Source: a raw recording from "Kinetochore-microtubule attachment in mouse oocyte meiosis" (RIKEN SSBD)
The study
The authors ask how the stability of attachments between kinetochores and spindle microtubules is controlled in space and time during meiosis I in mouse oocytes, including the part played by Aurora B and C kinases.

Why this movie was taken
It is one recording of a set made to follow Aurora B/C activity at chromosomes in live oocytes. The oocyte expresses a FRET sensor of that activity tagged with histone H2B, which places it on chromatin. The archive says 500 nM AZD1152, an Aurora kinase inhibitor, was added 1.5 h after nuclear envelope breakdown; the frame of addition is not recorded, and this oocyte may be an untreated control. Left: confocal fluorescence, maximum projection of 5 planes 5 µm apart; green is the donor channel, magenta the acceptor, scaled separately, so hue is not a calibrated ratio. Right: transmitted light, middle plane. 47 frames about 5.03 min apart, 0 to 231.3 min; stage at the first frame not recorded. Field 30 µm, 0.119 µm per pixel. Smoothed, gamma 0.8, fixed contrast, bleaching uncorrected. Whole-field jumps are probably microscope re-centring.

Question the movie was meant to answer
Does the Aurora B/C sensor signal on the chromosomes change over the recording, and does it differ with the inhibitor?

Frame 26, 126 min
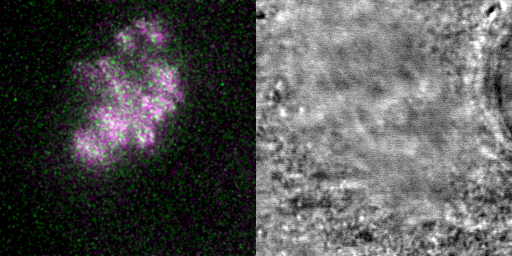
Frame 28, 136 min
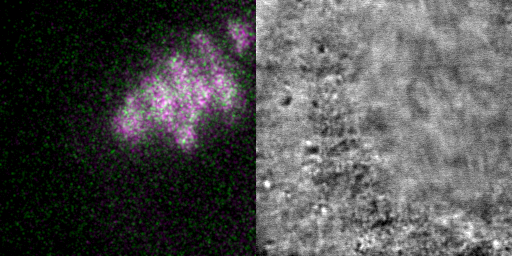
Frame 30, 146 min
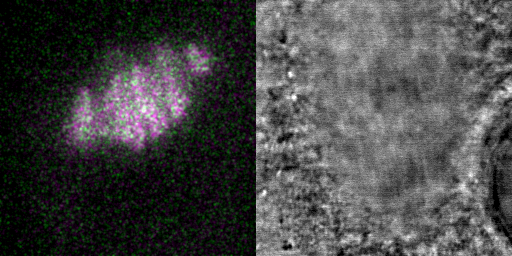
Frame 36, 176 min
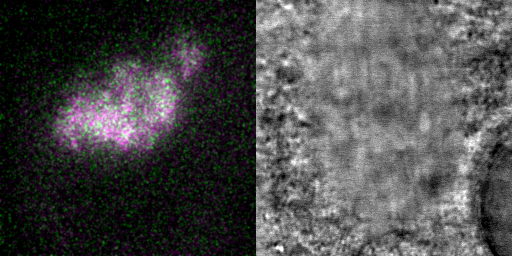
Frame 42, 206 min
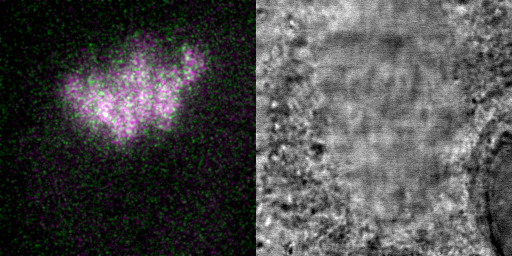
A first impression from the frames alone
Chromosome excursions recur on one flank of the belt, at about the same place, and become thin rods late on. A knob projects from this flank at 136-141 min, and a rounded body leaves and returns at about 161-171 min. A thin dim rod juts out at 201 min, and another appears at nearly the same place at 221 min, with a smoother margin between them (206-216 min). The notes treat these as separate excursions. Their shared position suggests one bivalent, or one weak site in the spindle, that repeatedly loses balanced attachment. The late projections are much thinner than the earlier rounded body, as if a homolog or chromosome arm were being stretched poleward while the rest stays in the belt. Aurora B/C is known to destabilise attachments, and the sensor ratio stays level here, so continuing error correction is a plausible but unproven cause. The opposite flank also forms lobes (191, 206 and 221 min), so the one-sidedness is only partial.

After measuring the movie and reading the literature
Chromosomes poke from both belt sides
In this one mouse egg, chromosomes and thin chromosome tips really do poke out of the crowded belt, but about as often on the other side, and the recording cannot show whether the same chromosome does it each time.

Before the first meiotic division, paired homologs (bivalents) gather in a belt, enter an elongating spindle and are stretched until both ends are held. The first reader saw bodies leave one flank of this belt repeatedly at one place, ending as thin rods, and suspected one bivalent or one weak spindle site.

The tests that would decide this cannot be run. Only a projection of 5 planes, 5 um apart, is supplied, every 5 min, with chromatin as the only label. Identity, attachment and cause are therefore untested.

What is seen, in one oocyte, is four episodes: a knob (frames 28-29), a body (33-34) and rods at 41 and 45. Frames 28, 34, 41 and 45 exceed the local background in both channels, weakly in the donor at 45. The body has about the signal of one bivalent and the rods about a third. A rod could be the end of a stretched bivalent, but overlap, tilt or poor focus in the projection could also make one look thin.

The one-sidedness fails. Projections occur in 12 of 18 frames on the lower flank and 12 of 18 on the upper. Over 24 detector settings each flank leads 11 times, with 2 ties. The claim keeps some support from the narrow rods: 41 and 45 are robust, whereas narrow upper projections depend on the settings.

The shared place is unresolved. Early lower-flank peaks stay within sd 0.7 um over frames 28-35, which fits one bivalent sitting at the edge. The two rods coincide along the belt to 0.0 um, and one registration puts knob 28 within 0.8 um of rod 41. Against a single place, the body at 34 lies about 3 um from both rods, and other lower-flank bumps lie farther along. With a fixed axis the body and rod 41 are only 0.7 um apart, and registrations disagree by about 1.3 um. A 4.3 um spread is also what the upper flank gives in 74-100% of random draws, so it is not evidence for a site.

L12 shows flank projections in 5 of 11 frames, on both sides. L10 and L22 were not testable.

The nearest paper opened, PMC3816256, describes a highly dynamic phase before biorientation and small oscillations after. Ordinary bivalent movement and stretching is the best reading (about 80%); one bivalent causing all four episodes is possible (about 12%). Aurora-driven correction is untested: the display ratio is flat but uncalibrated. The source paper could not be opened; only its abstract was read. Nothing new is established.

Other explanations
Probabilities overlap: several of these can hold together.
1) One bivalent in all 4 episodes: about 12%. For: early cluster, rod coincidence, 28-to-41 offset 0.8 um. Against: 34-to-rods offset about 3 um in direct registration, equal activity on the other flank. Identity untestable.
2) One weak spindle site: about 5%. For: the same positions. Against: other lower-flank peaks at +0.7 to +4.9 um; the shape of the belt alone favours mid-belt peaks. Four draws from upper-flank positions fall within 4.3 um in 74-100% of trials, so clustering that loose is not evidence. No tubulin label.
3) Rods 41 and 45 are the same bivalent end: about 45%. For: 0.0 um apart along the belt, similar width and intensity. Against: n = 2, chosen after viewing; two upper-flank draws fall within 0.7 um in 24-45% of trials.
4) Projection or focus: about 25% as a contributor to the thin look. Overlapping arms, or a tilted or partly out-of-focus bivalent between planes 5 um apart, could look like a dim rod. Pure noise, drift or splicing: about 2%, against local contrast in both channels.
5) Hyperstretched bivalent or separated univalent: about 3%. For: thin, about a third of a bivalent. Against: no lone homolog seen, no large displacement; without kinetochores it is not excluded.
6) Aurora B/C-driven error correction as cause: untested. The pooled display ratio is 1.15-1.30 without trend, but uncalibrated, and treatment is unknown.

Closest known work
Nearest: PMC3816256 (opened). Same: H2B live imaging of mouse oocyte meiosis I, prometaphase belt, highly dynamic phase before biorientation, low-amplitude oscillation after, bivalent stretching. Differs: kinetochore label, no count of belt-edge projections. Left as new: only a description of four episodes in one oocyte; no new behaviour established.
PMC6063951 (opened): frequent bivalent reorientation 2-6 h after nuclear envelope breakdown; rotation of one marked bivalent depends on Aurora. Differs: marked bivalent in hybrids.
PMC3898714 (opened): states that many bivalents undergo one or more rounds of error correction. Differs: cohesin and checkpoint focus.
PMC4507009 (opened): hyperstretched bivalents (over 12 um between homologous kinetochores) and oscillating univalents in aged oocytes. Differs: kinetochores tracked, larger movements.
PMC12457643 (opened): belt, spindle elongation, stretching; biorientation differs between inner and outer equator in Kif11-haploinsufficient oocytes.
PMC7363986 (opened): cites Yoshida 2015; fresh and vitrified oocytes.
PMC5665484 and PMC3220673 (opened): bivalent stretch and checkpoint; no belt-edge projections in the passages read.

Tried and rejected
Ring-background intensities included the belt halo and gave near-zero values for visible bodies; replaced by local side baselines. The mask-opening detector missed the visible knob and body; replaced by contour peaks, which find both.
Corrected since the first version: the 13% and 11% chance figures assumed uniform positions. The lens-shaped belt favours the middle, so the upper flank was used as an empirical null: 74-100% for four positions, 24-45% for two. The statement that early bodies and rods are 2.3-2.7 um apart under either axis holds for means only; pairs range from 0.7 to about 3 um with method. The probability that one bivalent makes all four episodes was raised from 5% to 12%, and that both rods are one bivalent from 25% to 45%.
Subtracting a smooth belt shape did not restore one-sidedness. Flank prominences do not differ (p = 0.71; successive frames not independent). Sensor ratio was not compared between movies because contrast is set per movie.

